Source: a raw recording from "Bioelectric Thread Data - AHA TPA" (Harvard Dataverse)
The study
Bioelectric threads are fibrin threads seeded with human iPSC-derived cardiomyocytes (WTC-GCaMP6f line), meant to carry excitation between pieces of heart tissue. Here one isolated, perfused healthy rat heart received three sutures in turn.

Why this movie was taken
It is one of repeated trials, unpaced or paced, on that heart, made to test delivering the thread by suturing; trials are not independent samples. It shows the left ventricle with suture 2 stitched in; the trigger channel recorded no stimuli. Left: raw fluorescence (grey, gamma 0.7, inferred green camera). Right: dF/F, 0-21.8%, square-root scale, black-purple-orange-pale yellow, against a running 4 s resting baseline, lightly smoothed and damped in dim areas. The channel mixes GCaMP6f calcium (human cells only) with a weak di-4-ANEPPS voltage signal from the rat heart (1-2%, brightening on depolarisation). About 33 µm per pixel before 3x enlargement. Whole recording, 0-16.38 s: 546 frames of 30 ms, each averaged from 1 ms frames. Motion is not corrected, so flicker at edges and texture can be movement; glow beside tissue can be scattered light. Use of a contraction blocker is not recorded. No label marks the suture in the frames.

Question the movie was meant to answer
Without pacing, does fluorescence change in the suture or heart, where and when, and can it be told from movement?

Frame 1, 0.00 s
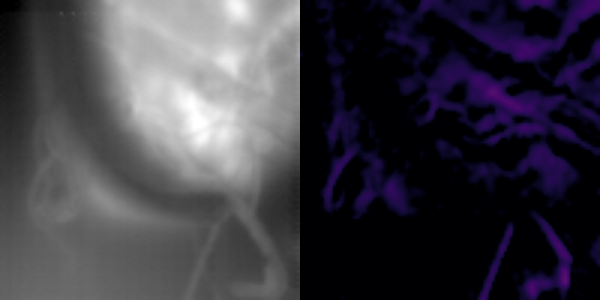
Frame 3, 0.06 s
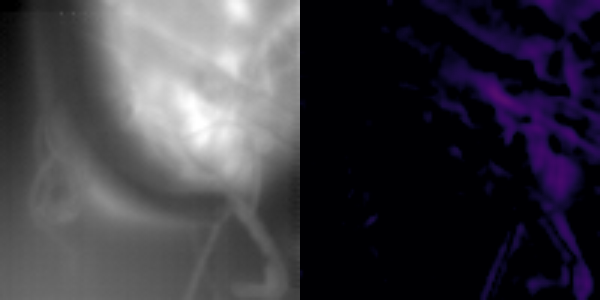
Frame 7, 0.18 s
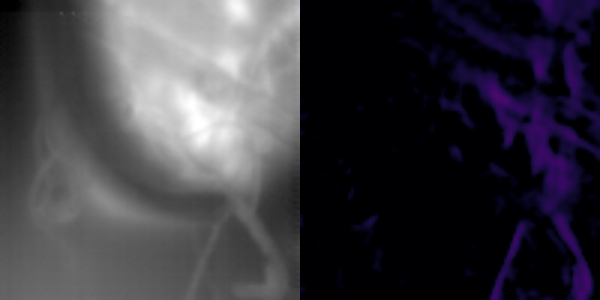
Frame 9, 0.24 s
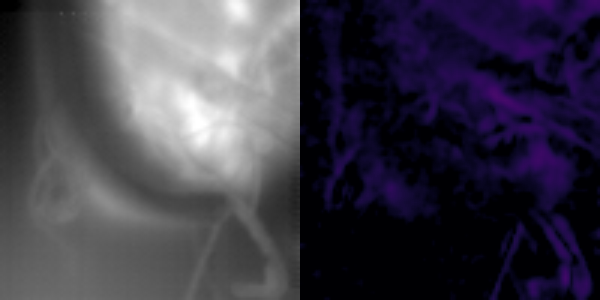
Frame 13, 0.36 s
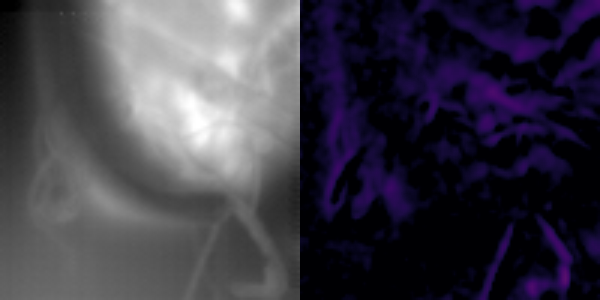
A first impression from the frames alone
Swing strength, dF/F texture and wall creep may share one slow cycle of about 8 s. The notes treat the waxing swing and the creep-and-return as separate, but the contact sheets suggest one cycle. In the strand kymograph the beat-rate stripes are strong around 1-2.5 s, weak near 3-4 s and 7-8 s, strong again at 8.5-10.5 s and weak by about 12 s. Whole-heart textures recur in pairs about 8 s apart: 0.45 and 8.48 s; 0.93 and 9.32 s (broad gain with dark gaps toward the exit); 1.38 and 9.80 s; 2.31 and 10.73 s (even gain with the exit raised); 5.83 and 14.19 s (crept out). The two sudden returns are also about 8 s apart. Inference: two near-equal rhythms around 3 Hz may be slipping past each other, the ventricle against either the atria (isorhythmic dissociation) or a pump. Their relative phase would then set swing strength and mean wall position. A slow fluid-draining cycle that changes tension could instead modulate both. Only about two cycles fit in the recording.

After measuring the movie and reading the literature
Eight-second heart drift; shared swing cycle unproven
In all six recordings opened from one perfused rat heart, the muscle sinks by about a hundredth of a millimetre and springs back, every 8 seconds where this could be timed, probably because of the perfusion set-up, while its beat-rate sway follows the same cycle in only two or three of the five recordings long enough to test.

What cannot be tested comes first: there is no pump, bath-level, pressure or atrial record, and each 16 s movie holds only two slow cycles. Everything here is one heart with one suture.

The first reader suggested that swing strength, dF/F texture and slow creep share one 8 s cycle, perhaps from two rhythms slipping past each other or from a fluid cycle. In this movie the pattern is largely there. Upper muscle sinks slowly and returns about 12 µm in half a second, at 6.39 and 14.52 s. Sway strength peaks at 1.4 and 9.1 s and its envelope correlates 0.83 at the sawtooth lag. Textures match best at 8.1 s, but that lag is also 24 heartbeats, and two of the five quoted pairs match poorly.

The boldest claim I keep is about the creep: present in 6 of 6 movies, with six timed intervals of 7.98-8.16 s in five of them while heart rate ranges from 2.82 to 3.07 Hz. An external rig cycle fits best, but that is inference. The lower wall barely moves in four trials, so the heart tilts or stretches on its tethers and a cause inside the heart is not excluded.

The link to sway is unsettled. The envelope repeats with the creep in 013 and 011, borderline in 016 (p from 0.03 to 0.33 depending on channel and null), and not in 014 or 017. The folded envelopes agree weakly across trials (mean r 0.16, p=0.03). A variable influence of the slow cycle is therefore possible.

The steady two-oscillator idea fared worse. Fitting a second line on half of a movie improved prediction of the other half in 2 of 12 tests, against 12 of 12 for an implanted line. The extra frequency changed between trials. A wandering atrial rhythm was not tested. A premature beat at 5.13 s accounts for part of the phase slip in 013.

Could processing have made this? Creep and sway are in the raw panel, so the 4 s baseline did not create them, though it shapes the dF/F textures. Two registrations agree on the return step. Frame averaging is unlikely to be the source: the step appears in movies averaged over 20 and 30 ms from 1 or 2 ms frames. The short excerpt does limit every claim about repetition.

The record does not mention these movements. The nearest paper opened, PMC6224482 (passages), tracks contracting hearts without describing this motion. The practical message is that dF/F texture here tracks position and sway; biological interest is low.

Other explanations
1. Two steady near-equal oscillators slip past each other (ventricle against atria or a pump). For: 013 sway has peaks at 2.71, 2.96 and 3.10 Hz, and sway phase slips about one cycle. An added steady line improves prediction of the other half of the movie in 2 of 12 half-to-half tests, in 013 (0.26 to 0.45) and 014 (0.34 to 0.58); both fail in the reverse direction. Against: it worsens prediction in the other 10 of 12, while an implanted steady line was recovered in 12 of 12. The best extra line changes between trials, 2.53-3.65 Hz, and in 013 lies 0.15 Hz from heart rate, not 0.12. As cause of both swing and position about 3%. An atrial rhythm that wanders in rate was not tested; about 10% for sway alone.

2. Slow fluid or tension cycle modulates sway. The reader's second idea; evidence both ways under (c), about 40% as a variable influence, under 10% as the sole control.

3. Ring-down after each return. For: 012 has its largest sway around its one return. Against: in 013 the maximum is about 2.8 s later and the residual waveform does not repeat at the sawtooth lag (r -0.43 to 0.11 in five trials). About 10%.

4. Heart phase coincidence: 8.13 s is 24 beats in 013. It contributes to texture pairs (about 80%) but cannot make the swing envelope.

5. Display, brightness or frame artefact: see full report; unlikely (about 2%) for creep.

6. Pacing or suture firing as cause of creep: creep is present in 3 of 3 unpaced and 3 of 3 paced movies opened; about 2%.

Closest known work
Nearest opened: PMC6224482 (passages only), sub-pixel tracking of contracting hearts hung from the aorta in a bath, with warnings about bath ripples, dust and bubbles. Same: motion tracking in optical mapping. Differs: the passages returned describe no 8 s creep-and-return and no wandering sway. What is left as new is only a description of this rig's motion.
PMC10952556 (passages only): review of mapping contracting hearts; the one hit was photobleaching and motion correction by ratio.
PMC6982486 (opened in full): human isorhythmic AV dissociation. Same: two near-equal rhythms. Differs: ECG; no steady second rhythm found here.
PMC7264405 (opening only): motion tracking in beating rabbit hearts.
PMC6004416 (opening only): cardiomyocyte-seeded fibrin microthreads.
Search was limited to openly licensed papers and matched titles and abstracts only.

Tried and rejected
A pump-line comb: the 1.23 Hz peak lies on the sawtooth's own harmonic series, so it is not evidence of a pump. Sidebands at ±0.123 Hz were mostly no better than a freely fitted line. A too sharply filtered action-potential detector gave spurious intervals and was discarded; the first detector missed one beat in 013; both replaced by a check. Voltage amplitude against swing envelope: -0.30 to 0.19, no consistent relation. A first attempt at independent registration failed on a software option and was redone. My first draft called the step nearly uniform and the swing largely separate from the creep; a check weakened both statements.

